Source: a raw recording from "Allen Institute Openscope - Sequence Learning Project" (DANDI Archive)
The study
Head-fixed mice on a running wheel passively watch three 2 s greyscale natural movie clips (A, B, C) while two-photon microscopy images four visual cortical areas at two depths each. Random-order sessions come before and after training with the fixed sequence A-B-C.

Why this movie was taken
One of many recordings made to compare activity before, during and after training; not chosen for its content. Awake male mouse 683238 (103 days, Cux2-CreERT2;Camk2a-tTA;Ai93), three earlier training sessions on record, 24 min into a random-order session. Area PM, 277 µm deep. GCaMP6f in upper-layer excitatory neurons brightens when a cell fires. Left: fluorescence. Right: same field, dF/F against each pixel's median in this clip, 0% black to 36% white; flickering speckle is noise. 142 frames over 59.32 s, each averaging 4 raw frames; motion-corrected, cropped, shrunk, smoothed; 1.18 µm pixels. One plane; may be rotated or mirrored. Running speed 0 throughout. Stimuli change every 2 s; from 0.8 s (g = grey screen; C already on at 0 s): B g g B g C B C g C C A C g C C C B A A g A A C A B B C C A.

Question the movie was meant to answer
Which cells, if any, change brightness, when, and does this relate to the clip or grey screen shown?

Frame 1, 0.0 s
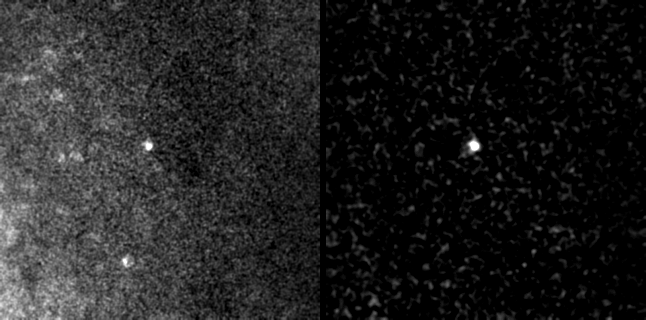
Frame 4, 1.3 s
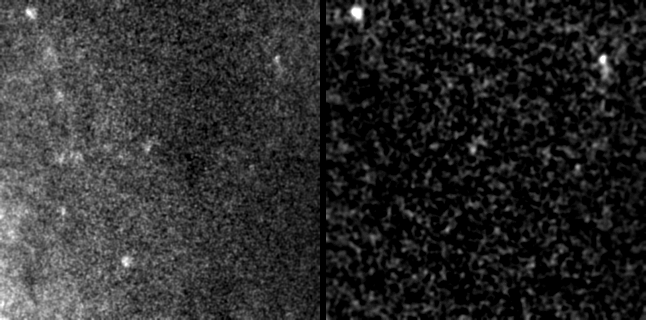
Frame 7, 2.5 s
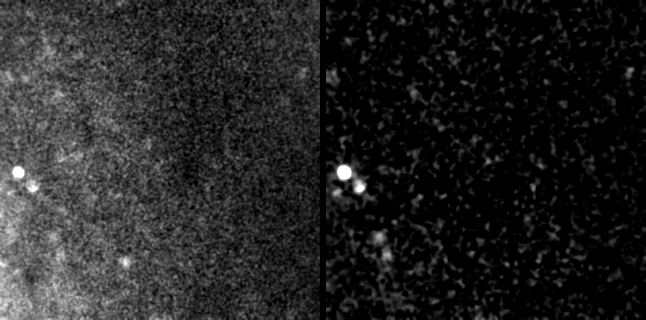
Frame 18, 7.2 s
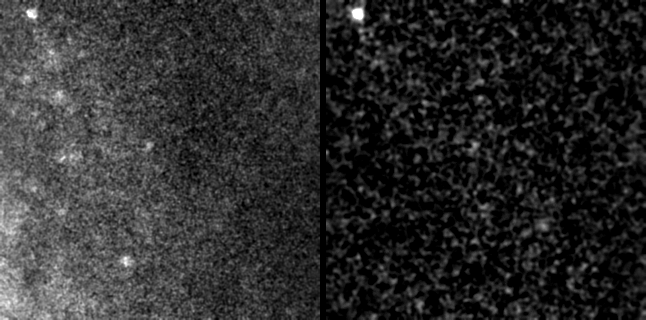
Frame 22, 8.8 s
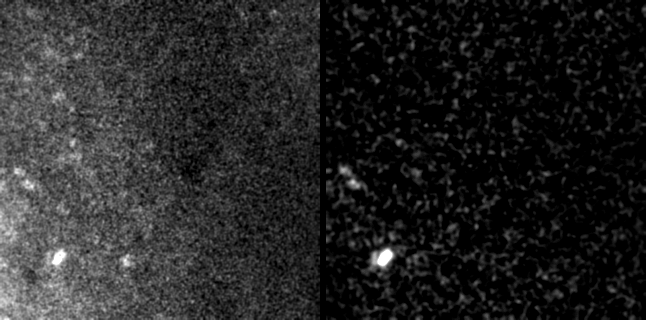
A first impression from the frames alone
Neurons take turns being excitable for roughly 10-20 s, which could mimic clip preference. Seen: the central soma bursts strongly only in the first 12 s; the bottom corner soma at about 10-12 and 16-20 s and not clearly later; a lower edge soma at 33.7, 35.8 and 38.7 s, in C, B and A in turn; the late-A soma at 38-46 s; another mainly at 45-59 s. Each window mixes stimuli or falls in a stretch rich in one clip: five of the seven complete As fall between 36.8 and 50.8 s, and three Cs run together from 28.8 s. Inference: slow changes in each cell's excitability, gating brief responses, could explain both apparent tuning and its loss. The early-B cell is least easily explained this way because its Bs were interleaved with other stimuli.

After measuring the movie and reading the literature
Neurons fire in bouts, but turn-taking is unproven
Several visual-cortex neurons of a quiet mouse fired only during part of a one-minute recording, but in the 12 to 13 cells that could be tested such bunching was not clearly more common than chance, and one cell that seemed to lose its preference for a film clip showed the same preference in recordings two days earlier and, once, five days later.

What was seen is real. In this quiet mouse, individual layer 2/3 somata in area PM flash for a second or two, and several do so in only part of the minute: the central soma at 0-12 s, the corner soma at 10-21 s, the late-A soma at 38-47 s and another after 45 s. Position held to 0.05 px and brightness to about 1%, and 40 off-cell regions gave 2 events, so drift, bleaching and noise do not explain it. One example was overstated: the left-edge soma also fired weakly at 11.8 and 13.5 s. Three of the 13 cells with at least three events spanned over 30 s.

General turn-taking did not pass its test. I removed each clip's average response and shuffled only among presentations of the same clip. In the 12 testable cells, neighbouring presentations were correlated, partly because calcium signals cross boundaries; from the second neighbour (about 4 s) there was no significant excess (p=0.10-0.87). The test finds 10-20 s windows in at least 98% of runs if all 12 cells have them, but only 55% if 4 do (15 s windows). So windows in nearly all cells are excluded; in up to about half they are not. Of the other movies, 0 of 3 from other mice and 2 of 2 from this mouse showed recurrence (p=0.028, 0.043, uncorrected).

The same field on other days is more telling. The early-B cell gave clear responses to 3 of 6 Bs here, 6 of 9 two days earlier and 1 of 7 five days later, against 0 of 23, 1 of 20 and 0 of 22 other presentations. Its preference is therefore not the product of a lucky window, though the last match rests on one event. Its responses declined significantly in 2 of 3 movies. More widely, preferred-clip responses declined in 9 of 69 tuned cells and rose in 2; in the main movie 5 of 11 declined. This post hoc count favours slow weakening, but several B cells fall together, which fits adaptation or a change of state as well as private excitability. The slow same-clip correlation pooled over 67 cells was not significant (p=0.18), and the central cell's B preference in training did not hold here.

The reader's caution about tuning is fair: 11 of 27 cells looked tuned under free shuffling, 6 when slow rates were preserved.

Variable gain on stable movie responses, and spontaneous events inflating tuning, are published (PMC8397750, PMC7728401). The record reports no result and no source paper was found. A 59 s excerpt is too short to settle this; cause, gaze and arousal are untested. Verdict: observation sound; general turn-taking unsupported; slow weakening in some cells possible.

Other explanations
1. Cell-by-cell windows of 10-20 s in most cells (first reader): about 5%. For: visible windows; p=0.03-0.04 in the same mouse's two other movies. Against; 0 of 3 movies of other mice.
2. Slow gain private to a minority of cells, multiplying true tuning: about 25%, overlapping the best explanation. For: early-B; central cell in rec_16014864 (B responses 2.3, 1.2, 15.3, 5.9, 11.9, 5.1, 5.6, -0.5, 1.0). Against: two cells chosen afterwards; the central cell's B preference did not hold here (0 of 6 Bs over 5; its largest scored response was to grey).
3. Shared weakening to a clip (adaptation or a change of state): about 30% as a contributor. For: 9 of 69 decline against 2 rising, 5 of 11 in the main movie; several are B cells that fall together (early-B, (20,170), (34,188)), with Bs early and late in the clip. Against: 0 of 23 tuned cells decline in the movie with most cells (rec_16015352, a running mouse); the central cell in training rises before it falls.
4. Arousal or gaze: cannot be tested; running was 0 throughout.
5. Axial drift, bleaching, splicing, display: under 5%.
6. Stimulus order: part of the effect. 11 of 27 main-movie cells pass p<0.05 for tuning under free shuffles, 6 of 27 under circular shifts that keep slow rate; mean eta squared 0.228 against 0.117.

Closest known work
Nearest: PMC8397750 (passages opened): mouse V1, repeated natural movie; sparse episodes stable in timing but unstable in gain, high trial-to-trial variability. Same: tuning kept, gain varies. Differs: V1, weeks rather than tens of seconds. Left as new: only the setting (PM, within a minute), in one clearly followed cell.
PMC7728401 (passages opened): sparsely active independent latent factors target distinct sets of neurons in zebrafish tectum and mouse visual cortex; spontaneous transients coinciding with a stimulus can inflate apparent tuning. Same: the confound proposed here. Differs: factors shared by groups of cells, not private excitability.
PMC11373856 (passages opened): mouse visual-area spiking; often a slow extra decay in autocorrelation at long lags, possibly from scale-free input or behavioural state. Differs: electrophysiology.
PMC8397766 (passages opened): drift of V1 movie responses over weeks. Differs in timescale.
PMC9481246 (abstract only): behavioural state contributes to apparent drift.
PMC10849505 (abstract only): sequence learning in mouse V1 layer 2/3; different question.

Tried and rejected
- Span test after merging events less than 4 s apart: not used, because with three bouts the smallest possible span makes P<0.05 almost unreachable.
- Presentation correlation on all ROIs, mostly one- or two-event cells: diluted, so repeated on cells with at least 3 events. In rec_16014864 it gave z=4.2 at lags 2-5, p=0.03 on event-based data.
- Lag 1: highly significant but contaminated by calcium decay and bursts crossing boundaries.
- Central cell as clip-tuned in the main movie: rejected (its second burst rises in grey), though B-locked in the fixed-order movie.
- My earlier draft said cells each fade on their own schedule and gating of at most half was allowed from a proportional estimate; the trend count and mixed-power run replaced both.
- Automatic detection missed the corner and late-A somata; added by hand, both versions reported.
- Late-A soma and (54,94): no events in either other movie of this mouse, so their tuning could not be tested across days.
- One isolated result at lags 8-12 in rec_16014782 (p=0.010) was not followed up; the same movie showed nothing at shorter lags.
- Raw-data handling: averaging 4 frames (0.42 s) and smoothing cannot make 10-20 s windows; a 59 s excerpt can, by giving few events and few repeats per clip. Median baselines in the clip would hide steady activity, not create bouts (inference).

